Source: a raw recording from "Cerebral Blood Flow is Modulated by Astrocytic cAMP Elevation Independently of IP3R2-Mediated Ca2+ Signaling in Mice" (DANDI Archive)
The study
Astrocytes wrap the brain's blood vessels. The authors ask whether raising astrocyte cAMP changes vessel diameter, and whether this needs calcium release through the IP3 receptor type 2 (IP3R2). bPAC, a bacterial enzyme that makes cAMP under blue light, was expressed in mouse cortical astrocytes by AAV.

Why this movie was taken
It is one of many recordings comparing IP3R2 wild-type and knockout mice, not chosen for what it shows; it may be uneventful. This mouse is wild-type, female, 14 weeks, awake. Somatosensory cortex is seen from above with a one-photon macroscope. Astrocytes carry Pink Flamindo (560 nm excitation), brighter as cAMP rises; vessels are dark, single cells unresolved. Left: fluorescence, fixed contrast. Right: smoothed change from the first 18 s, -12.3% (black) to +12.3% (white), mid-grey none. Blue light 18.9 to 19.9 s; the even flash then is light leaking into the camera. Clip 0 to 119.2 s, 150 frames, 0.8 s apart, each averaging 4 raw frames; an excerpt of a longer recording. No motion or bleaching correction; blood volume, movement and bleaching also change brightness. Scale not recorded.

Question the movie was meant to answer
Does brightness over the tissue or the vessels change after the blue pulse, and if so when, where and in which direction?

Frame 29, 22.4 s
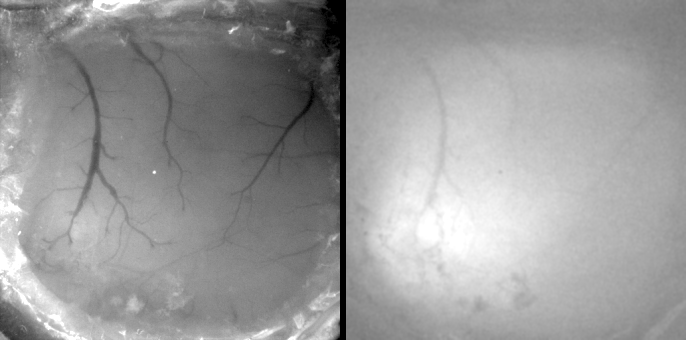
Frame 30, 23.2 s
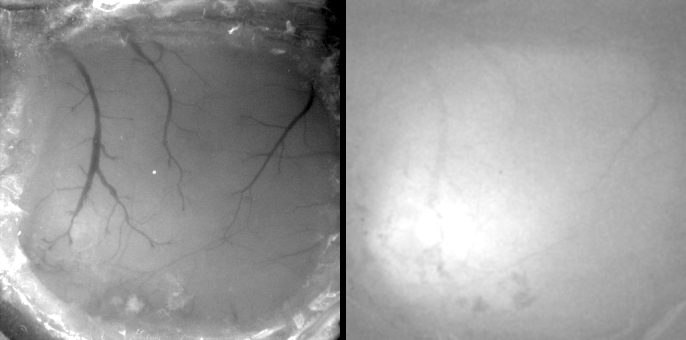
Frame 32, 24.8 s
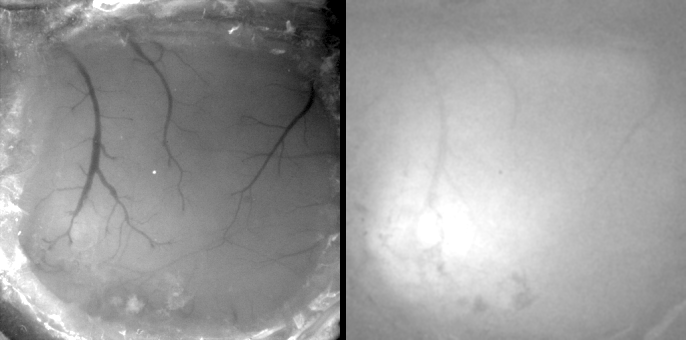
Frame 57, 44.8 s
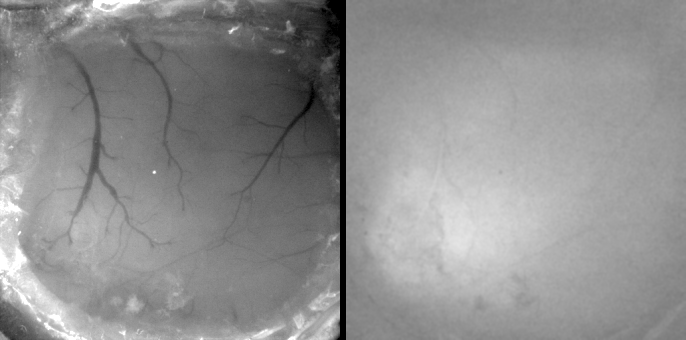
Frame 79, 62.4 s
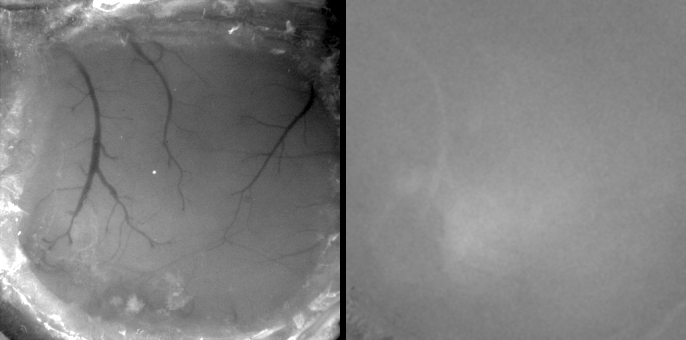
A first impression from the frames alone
The most responsive patch inverts: first among the brightest, then the darkest, with a sharp edge at a small vessel. Frames: at 22.4-27.2 s the oval patch is at the change map's upper limit together with the tissue across the small vessel. By 50.4-64.0 s it is darker than tissue on every side, with an abrupt border along the vessel, and the contrast has mostly gone by about 77 s. The patch is also paler than its surroundings in the raw view before the pulse, so it differs in expression, optics or overlying tissue. Established: one linear decay scales amplitudes but cannot reverse their order, and sensor saturation would keep the strongest site high for longest. Inference: (a) strong cAMP could drive faster clearance, for example through PKA-activated phosphodiesterase; (b) a delayed local rise in microvascular blood could subtract light from the patch, a hidden haemodynamic response below the resolution of the large vessels; (c) sensor bleaching or photoswitching could be greater where blue light was strongest, though the near-complete evening out by about 102 s argues against permanent bleaching. Option (b) bears directly on the study's question.

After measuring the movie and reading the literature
Equal cAMP glow, but one patch fades earlier
In two recordings of one mouse, a patch of cortex glowed about as strongly as its neighbour after a flash of blue light but faded roughly four to eight seconds sooner, perhaps because less cAMP was made there, although the cause was not tested.

No test available here can establish the cause: there is no blood-volume channel, sensor-only mouse, inhibitor or map of enzyme and light dose. What can be shown is a small, reproducible difference in timing.

Blue light raised the cAMP signal over the whole window. A pale oval on the left and tissue just east of it rose almost equally, 12.4 and 12.6%. By 53-66 s the oval had fallen to 2.2% while its neighbour held 4.7%. The gap reached 2.6% against a baseline scatter of 0.09% and had closed by about 100 s. Against tissue north and further east the order reversed. A second recording of this mouse repeats it (2 of 2; half-time map r=0.96). None of four other mice shows such a patch. The lag at half-decay is 3.6-7.5 s depending on recording and method.

Several parts of the first description fail. The oval was not stronger than the eastern tissue; both reached the display limit. It was not darker than everything around it, since the south and west rim were dimmer. The sharp border is chiefly fixed: resting image and early response both step at the same column, while decay changes gradually over about 28 pixels.

The first reader argued that one decay law cannot reverse the order. That holds for a linear decay, but these curves plateau and then fall in a sigmoid, and an exponential fits poorly. If the sensor is near its ceiling, height reflects sensor content and duration reflects how much cAMP was made. A common clearance rate with about 0.4 times the cAMP load in the patch fits better than a common load with a 1.2-fold faster rate, in both recordings, under block resampling and every drift tried.

Evidence against this reading is real. A free fit is better still. It agrees with equal rates in the main movie (ratio 1.00, interval 0.87-1.10), but in the second recording it makes the patch slower (0.75, 0.71-0.79), so the one-rate model is incomplete. The patch's 75-25% fall is shorter in both recordings, as faster clearance would predict. Peaks differ between recordings, so no fixed ceiling is shown. I put lower load at about 50%.

A local blood response is not excluded; equal fluctuation gain and no undershoot argue only weakly against it. Averaging, resizing and clipping cannot create the separation. Peak and duration agree fairly well in three of four other mice, so this is not a general rule.

That light dose governs size and duration of bPAC cAMP signals is published in cells (PMC5544736; PMC8522238). Only the regional in vivo case is left as new. The source paper could not be opened.

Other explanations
(a) Faster clearance in the patch, e.g. PKA-activated phosphodiesterase: about 18%. For: shorter 75-25% fall in 2 of 2 recordings. Against: the rate-only model (k ratio 1.19, 1.20) fits worse in 2 of 2; the free fit gives no faster patch in either (1.00, 0.75). East reached the same peak without faster decay, so strong cAMP as reported by brightness is not sufficient. Not excluded.

(b) Delayed local blood-volume rise: about 10%. Against: spontaneous fluctuations, partly haemodynamic at most, have equal gain in oval and east (0.98-1.03), and no undershoot follows. Neither excludes an evoked local change. For: blood absorption contaminates widefield fluorescence unevenly. No reflectance channel.

(c) Bleaching or photoswitching: about 3%. The patch returns to its neighbour's level.

(d) Different depth, cell mixture or overlying tissue (static border, bright granules): about 16% as main cause. It could also be why load is lower.

(e) Display clipping alone: under 3%; the separation persists in unclipped data.

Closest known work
Nearest: PMC5544736 (passages read): Pink Flamindo with bPAC in HeLa cells; peak amplitude and duration depend on blue-light duration. Same sensor and enzyme. What is left as new is only the regional in vivo case: neighbouring cortex with near-equal peaks and different durations, in one mouse. PMC8522238 (passages read): bPAC/PACmn in neurons; longer pulses give larger and longer-lasting cAMP-evoked currents, amplitude saturation mentioned. PMC3831346 (passages read): phosphodiesterase activity sets different cAMP decay in two neuron types in slices; precedent for the clearance rival. PMC12119086 (passages read): uneven blood-absorption artefacts; precedent for the blood rival. PMC6981284 (passages read): Pink Flamindo in cortical astrocytes in vivo, noradrenaline-driven, no bPAC. PMC12554215 (passages read): red-light PAC in cortical astrocytes; no comparable map in the passages read. PMC4596023 (passages read): cAMP sensor saturation calibration.

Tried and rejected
Display clipping as cause. Motion in the main movie. Single exponential decay. Shared half-time with only different steepness (rms 0.242 v 0.169 for shared rate; 298: 0.268 v 0.180). Different gain for spontaneous fluctuations. A sharp border in kinetics. Blue dose from the flash leak: inconclusive, because the rising sensor signal overlaps reflected leak light. Block bootstrap and drift scan, added on review: they support load over rate-only, but the free fit of 298 rejects equal rates.

